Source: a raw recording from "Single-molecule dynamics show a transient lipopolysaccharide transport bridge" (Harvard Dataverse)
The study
The authors label one subunit at a time (LptA, B, C, D or E) of the machine that carries LPS from the inner to the outer membrane, and film single molecules in bacteria, inferred to be live Escherichia coli. Some strains make extra or altered subunits, or have LpxC inhibited, each with controls.

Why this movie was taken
It is one of several recordings of labelled LptA, the periplasmic subunit, in cells induced with arabinose (concentration unknown) to make extra wild-type LptC; uninduced controls were also filmed. Yellow to white is LptA (tag and dye unknown). Blue is one inverted phase-contrast still of the cells, taken about 28 s earlier and repeated in every frame, so it cannot show change and may be offset. TIRF lights only the side of each cell next to the coverslip. 150 frames, 0.10 s apart, 0 to 15.2 s: the start of a 51 s recording. Spot-rich crop 30.7 µm wide, 0.080 µm per pixel; lightly smoothed, background subtracted, fixed contrast, no bleach or drift correction. No stimulus during filming. Spots can vanish by bleaching, blinking or leaving the lit zone; some may be dye on the glass.

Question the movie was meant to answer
How do LptA spots behave over time in cells induced to make extra LptC, compared with uninduced cells?

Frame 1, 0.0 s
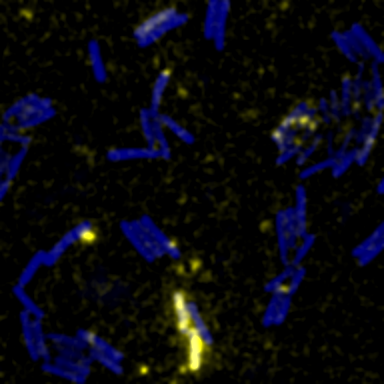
Lpt proteins build a bridge that carries LPS across the E. coli envelope. In other work, LptB2FG in the inner membrane uses ATP to pull LPS out of the membrane and pass it to LptC. LPS then moves along the jellyroll folds of periplasmic LptA to LptD, which inserts it into the outer membrane with LptE (PMC8727689). LptA joins the two ends, so how long it stays in one place can report on how stable the bridge is. Extra LptC could give LptA more inner-membrane docking sites, or draw it into incomplete complexes that move with the membrane or let go sooner.

At the start, detectable LptA is sparse and very uneven between cells. Most rods carry little or no signal, while a few have single spots along their sides or near a pole, compatible with LptA held in the envelope. Two end-to-end rods glow along nearly their whole length, too densely to resolve molecules, while a rod lying against them stays dark; they may be heavily labelled or damaged cells that trapped dye. The brightest compact spot, beside the free end of the curved chain, is far too bright for one molecule and is probably an aggregate or dye clump. One cell in the upper pair has a fainter, diffuse glow, and part of a crowded cluster is studded with spots. Spots away from any cell are probably dye on the glass. One frame cannot separate bridged from diffusing LptA; persistence and movement must do that.

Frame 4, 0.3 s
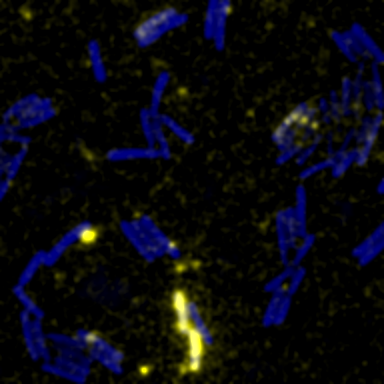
Some LptA is already held in place while other molecules come and go within three tenths of a second. The spot on the flank of the small side-by-side group stays put in every frame. A soluble periplasmic protein would probably cross much of a micron in 0.1 s and blur, so this LptA, if inside a cell, is likely attached to something. It need not be a complete bridge: LptA riding on LptC in the inner membrane could creep too little to notice this soon. Spots on bare glass persist equally well, so stillness alone proves nothing. The LptA on the cell cluster below the curved chain brightens and wavers by about 0.2 µm between frames, as a molecule on a mobile membrane partner might.

The spot at the tip of the upper rod in the central branched group falls sharply by 0.1 s and is gone by 0.2 s, through release, bleaching or blinking, while a new focus appears beside the topmost rods at 0.2 s. In the studded part of the crowded cluster, and along the two glowing rods, bright patches change from frame to frame, as overlapping mobile molecules would, but flicker could do the same.

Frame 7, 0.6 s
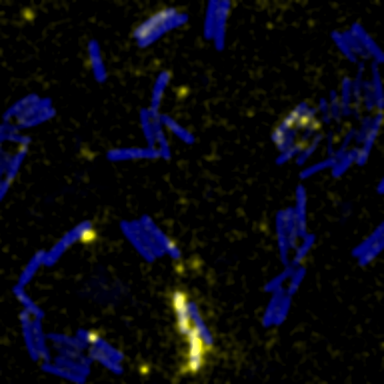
The densely labelled rods rearrange their LptA signal while some isolated LptA stays held. The middle of the upper glowing rod dims between 0.4 and 0.5 s and stays weaker at 0.6 s, when the lower rod also looks thinner, while the upper rod's outer pole remains bright. The rod as a whole loses only about a tenth of its signal for these two frames, too little and too brief to call a lasting loss. Bleaching of many dyes within one 0.1 s exposure is unlikely; mobile LptA moving along the cell or out of the lit zone, or flicker, would explain it better. The bright pole may hold more molecules or a bound pool, but nothing shows that these are bridges.

The flank spot on the side-by-side group now lasts six tenths of a second without clear displacement, strengthening the case for attachment, though not showing to which membrane. The spot on the cluster below the curved chain sharpens and brightens close to its starting place, as if a molecule slowed or settled closer to the glass, but dye flicker could do this too. A spot beside the topmost rods, first seen at 0.2 s, lasts to 0.5 s and is gone at 0.6 s, through release, bleaching or blinking.

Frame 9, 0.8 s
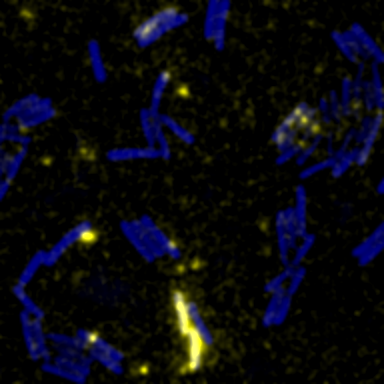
The upper glowing rod holds a mobile or flickering labelled pool: its dimmed middle refills by 0.7 s and is bright along its length at 0.8 s, while its outer pole fades. Bleaching cannot reverse, so it was not the main cause of the dimming, and the bright pole was not clearly a bound pool. Molecules probably spread from the pole and also arrive from the unlit side of the cell. Crossing about a micron in 0.1-0.2 s would suit unbound periplasmic protein, or free dye in a damaged cell, better than LptA in bridges. Blinking of many dyes, or the rod shifting in the lit layer, remains possible.

Signal also returns near the tip of the upper branched-group rod, faintly at 0.7 s and clearly at 0.8 s, about 0.2 µm inward from where it was lost. The earlier loss may have been blinking of a slowly moving molecule; a second LptA arriving is equally possible. The LptA on the flank of the side-by-side group still holds its place, and that on the cluster below the curved chain stays bright and nearly still.

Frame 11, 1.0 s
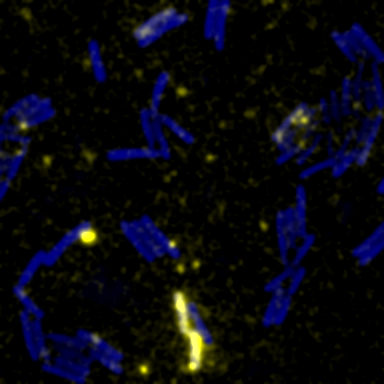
The LptA on the cluster below the curved chain drops out of clear view after about 0.9 s near one place, while the LptA on the flank of the side-by-side group outlasts it. The first dims and blurs slightly at 0.9 s, and at 1.0 s is only a faint trace that lies about 0.2 µm farther along the cell. One molecule lost partway through an exposure could give that intermediate brightness, but the shift as it fades also fits LptA loosening from a site and starting to move, with bleaching not excluded. The flank LptA has now stayed in place for a second.

At the branched-group tip, the returned signal fades at 0.9 s and is gone at 1.0 s, fitting blinking or brief visits by LptA. A new focus brightens on the upper left-hand group and is sharp by 1.0 s, as expected for LptA slowing or docking there, or for a dye recovering.

In the upper glowing rod, signal again favours the outer part as the inner half dims. This back-and-forth supports a mobile pool, though rod motion in the lit layer remains possible.

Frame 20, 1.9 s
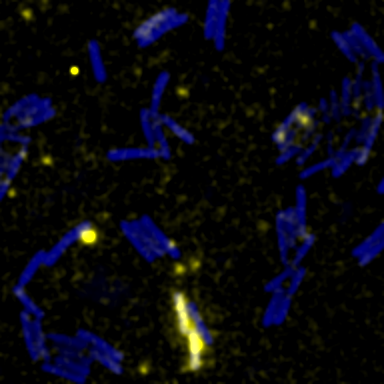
The envelope now shows LptA behaviours side by side: molecules held for seconds, and others that creep along a cell and are lost. LptA on the flank of the side-by-side group has stayed in place for 1.9 s, brightening and fading without a clear step. In the studded part of the crowded cluster, one focus has also kept its site since the start while signal around it rearranges, suggesting bound LptA amid a mobile or flickering population. Both fit attachment to a slow or anchored complex, possibly a bridge. However, the pair of spots on bare glass near the flank spot last as long and flicker as much, so dye stuck to the glass remains possible.

Other LptA moves. On the topmost rods a focus at 1.1-1.4 s shifts about 0.4 µm along the cell, and on the upper left-hand group the focus creeps a few tenths of a micron until about 1.6 s, before another lights about 0.6 µm away at 1.8 s. Slow travel with an inner-membrane partner would do this, though successive molecules could too. The LptA lost below the curved chain does not clearly return, which makes a brief blink less likely but leaves release or bleaching.

The glowing rods stay densely labelled, their patches shifting without a consistent direction. The sharp spot appearing off-cell at 1.9 s is not evidence of LptA binding in a cell.

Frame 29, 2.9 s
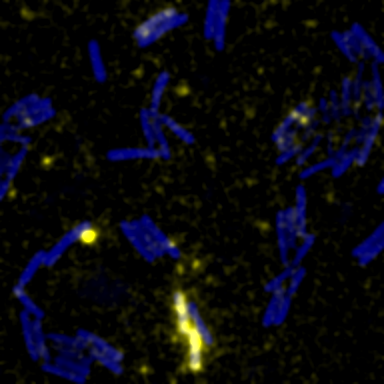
LptA on the flank of the side-by-side group is still held at 2.9 s, slightly dimmer for part of this time but without visible displacement. Its position scatters by only about 0.03 µm, which favours an anchored or very slow complex over LptA wandering with LptC, though glass-bound spots scatter as little, so it still does not prove a bridge.

Other LptA is held for less time. In the studded part of the crowded cluster, the focus at the end away from the other cells is bright to 2.3 s, drops at 2.4 s and is gone by 2.7 s, while its neighbour stays. Because the neighbour remains lit, local release or bleaching fits better than that whole cell tilting out of the lit layer. LptA also shows briefly at the joint of two rods in the curved chain, brightest at 2.2 s, and on an upper flank of the forked group at 2.1-2.3 s. A focus appears at the edge of the cluster below the curved chain from 2.4 to 2.7 s, about 0.2 µm from the site lost earlier, then is lost: perhaps brief docking, or a blink.

Spots on bare glass brighten sharply at 2.4 s and fade again, so brightness alone cannot report binding here. The densely labelled rods keep shifting internally; the lower one has dimmed by somewhat under a tenth.

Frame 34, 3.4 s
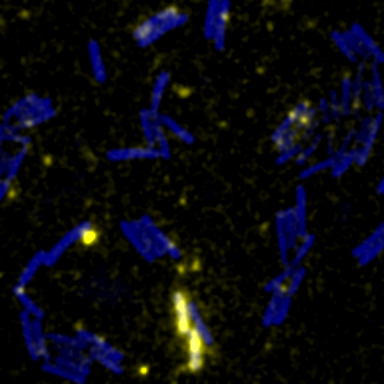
LptA keeps arriving at and leaving single sites while a smaller held set persists. A focus appears on the topmost rods at 3.4 s, and at the joint between two rods of the curved chain the signal seen on and off in the preceding second strengthens again from 3.2 s. This could be LptA docking at a pole or septum, or dye flicker. Another focus shows among the lower rods of the forked group at 3.3 s and is stronger at 3.4 s, within about 0.1 µm of one seen there in the first few frames; it could mark a site LptA re-occupies or a blinking dye, and since it lies near a gap between rods, that dye may be on glass. The upper left-hand group's focus keeps its site and is brightest at 3.2 s, then fades without moving away, through release or dye loss.

LptA on the flank of the side-by-side group has now held for 3.4 s, and two foci in the studded part of the crowded cluster also stay put. Single sites thus differ in persistence, but nothing yet ties that to extra LptC.

The two glowing rods rearrange internally and separate visibly where they meet, as expected if each cell keeps its own labelled pool.

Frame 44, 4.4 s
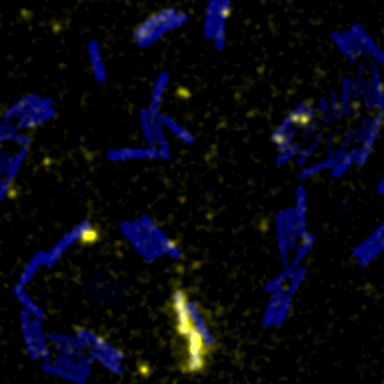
LptA on the topmost rods has settled into a longer stay but does not keep one site: the focus that appeared at 3.4 s remains bright through 4.4 s while wandering about 0.4 µm along the cell, more than ten times the scatter of the flank LptA. That is what LptA carried by a slow membrane partner, such as LptC in the inner membrane, would do, rather than LptA pinned in a bridge. On the cluster below the curved chain, LptA shows from 3.4 s and moves about half a micron along the cell by 3.9 s, then back by 4.3 s. That too looks like a confined, mobile molecule, though two alternating molecules would look alike.

LptA on the flank of the side-by-side group now exceeds four seconds at one site. Of the bare-glass pair beside it, one member drops abruptly to about 60% near 4.0 s and stays low while the other is little changed. A step like that is expected when one of a few dyes bleaches, so dye loss on glass is visible on this timescale.

Elsewhere signals are shorter-lived: the foci at the curved-chain joint and in the forked group's lower rods fade early in this interval, through release or dye loss. In the studded part of the crowded cluster, two foci persist side by side and the far-end focus lost at 2.7 s has a successor by 3.9 s, so that loss may have been a blink.

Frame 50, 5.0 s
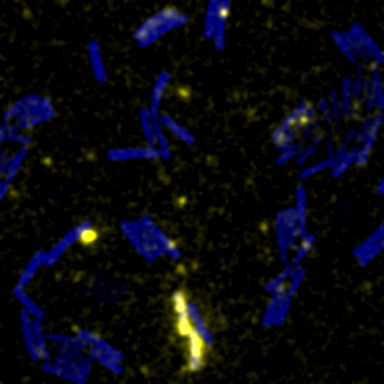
LptA on the topmost rods stays in view and is now among the longer-followed molecules: its focus has lasted about 1.6 s since 3.4 s, remains bright at 5.0 s and has drifted about 0.4 µm along the cell from where it began. LptA on the flank of the side-by-side group has held one site for 5 s. The two therefore look like different states, slow travel and anchoring, although stillness is shared by dye on the bare glass beside the flank group, where one spot of the pair persists and the other stays dim after its earlier step.

A further LptA is now held for several tenths of a second on a flank of the forked group's upper rods, clear from 4.5 s.

Other sites lose LptA. The focus on the cluster below the curved chain weakens after 4.4 s and is gone by 5.0 s, and the far-end focus in the studded part of the crowded cluster blurs into a diffuse patch after 4.7 s. Release into a mobile pool could do this, but a glass-bound spot below the cells also drops out abruptly by 4.8 s and is partly back by 5.0 s, so blinking alone produces similar endings. Residence times therefore need comparison with uninduced cells.

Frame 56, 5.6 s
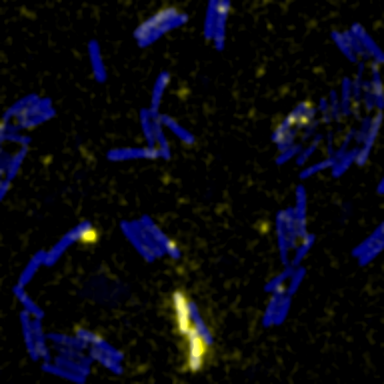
LptA on the topmost rods flickers while it keeps drifting. Its focus stays bright through 5.3 s, halves at 5.4-5.5 s and is recovering at 5.6 s, by when it lies about 0.65 µm from where it appeared at 3.4 s. Partial dimming with continued creep fits LptA on a slowly moving inner-membrane partner such as LptC, seen through a flickering dye or moving in the evanescent light. Alternatively, one dye of two may have bleached, leaving a neighbouring molecule, and a dim focus is harder to locate.

LptA on the flank of the side-by-side group is still held at 5.6 s, and the flank LptA of the forked group persists. In the forked group's lower rods a focus flashes at 5.4-5.6 s within about 0.2 µm of the site lit at 0.0 and 3.4 s, so one place there is re-occupied or one dye blinks. In the studded part of the crowded cluster, two adjacent foci persist, while the far end sharpens around 5.4 s and then spreads into haze again, as expected for brief capture from a mobile pool or for flicker.

An off-cell spot above the side-by-side group flares for two frames, at 5.0-5.1 s, then falls back to its usual dim level, so brief bright events need not mean binding. The glowing rods redistribute signal, and the lower one is now about 15% dimmer than at the start.

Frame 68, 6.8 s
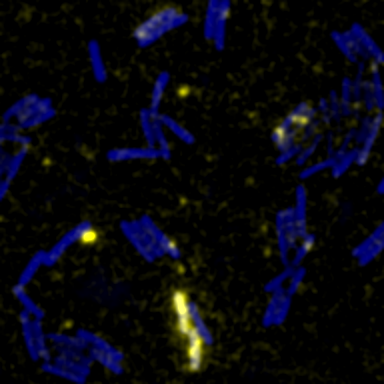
LptA on the topmost rods is still present and still mobile: its focus is fully bright again at 5.7 s, so the dimming just before was temporary. Between 6.2 and 6.8 s it shifts about 0.4 µm back along the cell edge, then fades. Over 3.4 s it has roamed about 0.7 µm, with a spread that grows with time as in slow diffusion (roughly 0.03 µm²/s). In other work single inner-membrane TonB was confined within about 0.27 µm radius and outer-membrane FepA within 0.18 µm (PMC5147803), so this excursion suits an inner-membrane partner, possibly LptC, better than a tie to the outer membrane. Handover between neighbouring molecules could mimic it.

LptA also remains on a rod flank in the forked group through 6.8 s, shifting a few tenths of a micron. At the branched-group tip a focus at 6.1-6.6 s moves about 0.5 µm inward, another slow traveller, and a brief focus shows in the upper left-hand group near 6.6 s.

LptA on the flank of the side-by-side group has now held for 6.8 s. In the crowded cluster, the adjacent pair persists while its far end brightens again at 6.8 s, about half a micron from where it was brightest at 4.1-4.4 s, compatible with recapture from a mobile pool at a neighbouring site. A one-frame spot on glass at 6.0 s shows that dye alone can mimic a brief binding.

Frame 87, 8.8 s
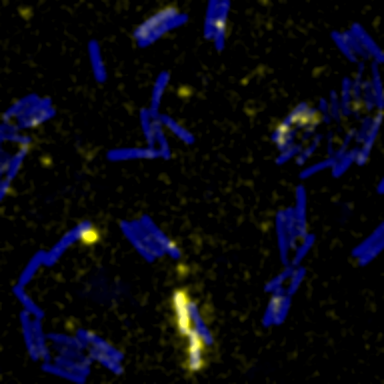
LptA becomes clear again on the topmost rods after a dark gap at about 7.3-7.8 s. The focus returns at 7.9 s about 0.4 µm from where it was last seen, then travels roughly 0.7 µm inward and along the rods by 8.5 s, after which it almost stops. The short gap and nearby return favour one slowly moving molecule with a blinking dye, though a second LptA cannot be excluded. Fast travel followed by a pause would suit LptA on a mobile inner-membrane partner that then became anchored, but too few positions exist to show this.

LptA settles on the lower edge of the upper left-hand group at about 8.0 s and keeps that site through 8.8 s, as docking would. In the forked group, LptA on the rod flank flickers, persists to 8.5 s, then is lost. Its lower rods gain a focus from 7.1 s and by 7.9 s two, about a micron apart along one rod, so the elongated patch at 8.8 s is more than one molecule.

LptA on the flank of the side-by-side group has held for 8.8 s. In the crowded cluster a far-end focus stays at one place from 6.8 s, and the adjacent pair is briefly lost in a brighter arc around 8.5 s. The glowing rods stay densely labelled, although the lower one is now about a fifth dimmer than at the start.

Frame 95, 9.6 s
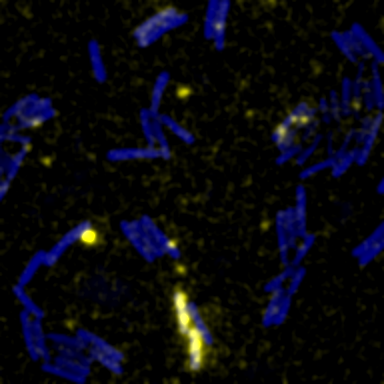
LptA on the topmost rods nearly stays put after its earlier travel: from 8.8 to 9.5 s the focus remains within about 0.2 µm and only dims at 9.6 s. The pause noted at 8.5 s has therefore lasted about a second, which suits capture by a slow or anchored complex, although its position still scatters two to three times more than that of the flank LptA. A second LptA that simply docked there would look the same, and the dimming could be a blink or the start of its loss.

In the lower rods of the forked group, the two foci fade from 8.9 s and are almost gone by about 9.2 s, leaving no track. Separate molecules bleaching or dispersing would fit better than one firmly bridged LptA. The LptA on the lower edge of the upper left-hand group keeps its site, though its brightness dips.

The arc in the crowded cluster thins, so that its adjacent pair is separable again by 9.2-9.3 s. Held LptA probably persisted beneath a changing mobile or flickering signal. LptA on the flank of the side-by-side group has now held for 9.6 s, and the glowing rods remain densely labelled.

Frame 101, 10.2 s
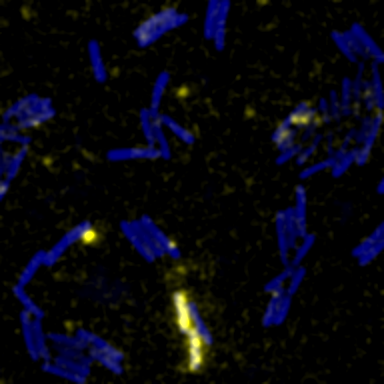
LptA on the topmost rods ends its stay: its focus is still clear at 9.7 s, fainter at 9.8-9.9 s and gone by 10.0 s, with no track leading away. The docked phase there therefore lasted a little over a second after the inward shift. Release into fast periplasmic diffusion or dye loss both fit, and earlier dark gaps at these rods mean a blink is not excluded.

In the lower rods of the forked group, LptA shows at one site by 9.9 s; at 10.0 s a second focus lies more than a micron away, and from 10.1 s only the second remains. Seeing both at once suggests two molecules in succession, though one LptA that hopped partway through an exposure would look alike.

The crowded cluster's far end fades into haze again while signal at the adjacent pair persists, briefly sharpening at 10.0 s. LptA on the flank of the side-by-side group, dimmer but unmoved, has now held for 10.2 s.

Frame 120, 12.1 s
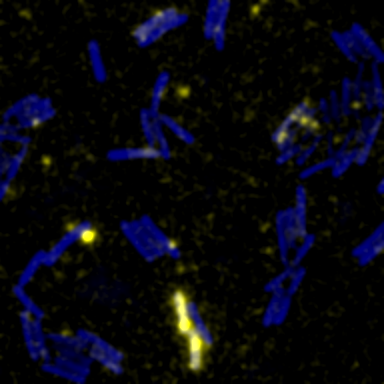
LptA is held at more than the flank site. On the lower edge of the upper left-hand group, the LptA that arrived at about 8.0 s keeps its place to 12.1 s with no more scatter than the flank LptA, and one focus of the crowded cluster's adjacent pair has been at its site since the start. Docking to a slow or anchored complex would do this; bridges and LptC-only complexes cannot be told apart by stillness alone. LptA on the flank of the side-by-side group brightens around 11.5-11.8 s, then dims, unmoved after 12.1 s.

Elsewhere occupancy is brief. A weaker focus appears on the topmost rods at about 10.6-11.2 s, within about 0.1 µm of where the last one was lost, and fades by 11.3 s; return to the same place favours a blinking dye, though rebinding is possible. The second focus in the lower rods of the forked group is lost by about 10.6 s.

New persistent foci light at about 11.1 s on the edge of the cluster below the curved chain and at about 11.4 s just off the curved chain itself. The second is probably on glass, so a sudden arrival that stays is not by itself LptA docking.

In the crowded cluster, foci around the adjacent pair rearrange, briefly forming a short row at 11.8 s, while the far end fades and then refills at 12.1 s. That repeated refilling supports exchange with a mobile pool, though many flickering dyes remain possible. The glowing rods stay densely labelled.

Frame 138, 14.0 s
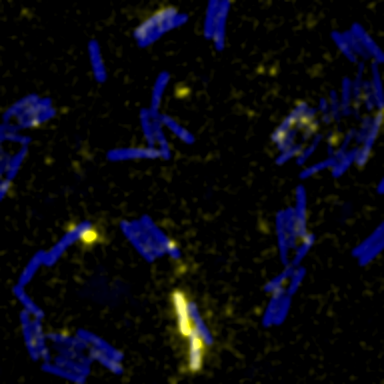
LptA on the flank of the side-by-side group is still held after 14.0 s without visible displacement, as is the steady focus in the crowded cluster; these are the longest stays of single foci followed on cells. An anchored complex explains both well, but dye on glass beside or under the cell is not excluded. The LptA on the lower edge of the upper left-hand group has now held its site for about six seconds, fluctuating without a lasting loss.

Elsewhere LptA binds more briefly. On the topmost rods a focus shows at 12.1-12.6 s, about half a micron farther along than the one lost at 11.2 s, then disappears. In the forked group a focus on the lower rods is clear at 12.4-12.9 s and lost by 13.1 s, then another appears on a flank of the upper rods from 13.4 s and is still there at 14.0 s, overlapping with a return on the lower rods at 13.6-13.9 s. These are separate molecules, since the sites lie more than three microns apart and are lit together.

The densely labelled rods still redistribute: signal reaches the lower rod's far pole at 13.1 s, and by 14.0 s that rod is dimmer while the upper one is evenly filled. Mobile LptA or free dye would do this, though tilting or flicker could contribute.

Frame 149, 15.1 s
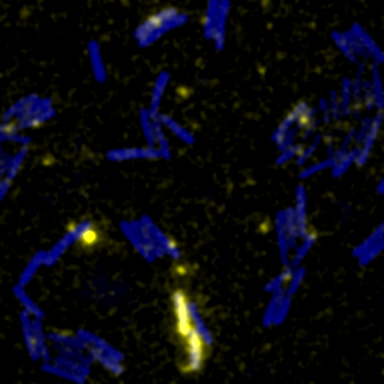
LptA is caught in slow motion in the upper pair, on the rod with the diffuse glow. A focus sharpens out of the glow at 14.2-14.3 s and creeps about 0.7-0.8 µm along the rod by 15.1 s, dimming only at the end. It does not clearly stop, so LptA riding on a mobile membrane partner explains it better than anchoring, though successive molecules in a labelled cell could look alike.

In the crowded cluster, the far end and most foci fade by 14.4 s, leaving as the main focus from 14.5 s the one that has kept its site since the start: probably held LptA outlasting a mobile or flickering pool. In the forked group, the upper-flank focus dims, then returns about 0.4 µm away by 14.9 s, through slow movement or replacement; LptA also shows on the lower rods from about 14.4 s. A new focus lights at the far edge of the topmost rods from 14.7 s.

LptA on the flank of the side-by-side group has now held for 15.1 s, and that on the upper left-hand group for about seven seconds, while the lower glowing rod fluctuates without recovering its starting brightness. Held, creeping and brief LptA thus coexist, but only the uninduced cells can show whether extra LptC shifts that balance.

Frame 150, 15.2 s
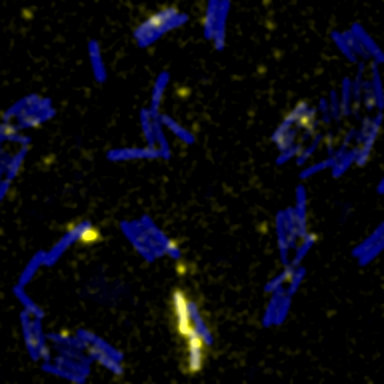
Over this last tenth of a second the held LptA stays put and only the crowded or mobile signal redistributes. In the lower glowing rod, signal stands out as a compact focus near the end facing its neighbour while the rest dims, and the upper rod stays bright. Mobile LptA or free dye moving within one cell could do this, but it is one more fluctuation like the earlier ones, so I would not call it capture at a pole.

On the cluster below the curved chain, the focus that has sat at its upper edge since about 11.1 s brightens at the same place. A brightness change without movement is more simply dye flicker than LptA arriving, and being at the outline it may be on glass. LptA on the flank of the side-by-side group is still held, now for 15.2 s, as is the steady focus of the crowded cluster; the foci in the upper pair and on the forked group's upper flank lie close to where they were a tenth of a second before. The cluster's far end gains haze again, which a mobile pool or flicker would explain.

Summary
In other work, LptA links the inner-membrane Lpt complex to LptD in the outer membrane, giving LPS a periplasmic bridge. Here labelled LptA is sparse in most cells and behaves in three ways. Some is held: foci on the flank of the side-by-side group and in the crowded cluster keep their sites within about 0.03 µm from 0 to 15.2 s, and one on the upper left-hand group does so from about 8.0 s. Some creeps: on the topmost rods a focus seen at 3.4-7.2 s and again at 7.9-9.9 s roams along the cell with a spread that grows with time (roughly 0.03 µm²/s), as LptA on an inner-membrane partner might. Other foci last only tenths of a second to a second or two, and often return near a lost site, through a blink, rebinding or a new molecule. In two densely labelled rods, signal redistributes throughout, suggesting a mobile pool of LptA or free dye; the lower one loses about a fifth of its signal by 7 s, then levels off, while the upper one does not.

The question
Partly. In these induced cells held and mobile LptA coexist (flank focus at 0.0, 1.9, 5.0, 10.2 and 15.2 s; topmost rods drifting from 3.4 s), but most isolated foci move. Set beside sister recordings, the difference is in mobility: about 10% of isolated cell-associated tracks stayed within 0.1 µm over 0.3 s in four induced recordings (23 of 242, including this one), against about 60% in two uninduced ones (30 of 51). A stricter brightness cut gave 17% and 82%. That fits extra LptC drawing LptA onto mobile inner-membrane complexes and away from anchored bridges, but the cause is inferred. Only two controls and chosen crops were compared, with different labelling density, and bleaching and blinking prevent a true residence time. Stillness is also weak evidence for a bridge: a spot on bare glass beside the branched group is present in every frame, so dye on glass matches the longest cell stays. Whole-field recordings, with bleaching measured under the same illumination, are needed.

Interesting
1. The two end-to-end rods carry far more signal than their neighbours, and it redistributes within 0.1-0.2 s (0.5-0.8 s; 15.1-15.2 s). They may be permeable cells holding free dye, or cells with excess unbound LptA. The contrast is certain; the cause is not. A viability stain, a dye-only control and photobleaching recovery would separate these.

2. The LptA on the topmost rods travels, then nearly stops (7.9-9.5 s), while a focus in the upper pair travels about 0.7-0.8 µm without clearly stopping (14.2-15.1 s). LptA might move with an inner-membrane complex before joining LptD. Confidence is moderate for the slow movement and low for the capture, since successive molecules look alike. Sparser labelling, faster imaging and a second colour on LptD, with LptD-depleted cells as control, would test it.

3. Signal repeatedly fades and refills at the crowded cluster's far end (lost at 2.7 s, back by 3.9 s, bright again at 6.8 and 12.1 s), but at places up to about 0.7 µm apart. This could be a mobile pool confined in that cell rather than one docking site. Confidence is low to moderate, since blinking fits too. Compare recurrence with glass spots and fixed cells, and map it against labelled LptD.

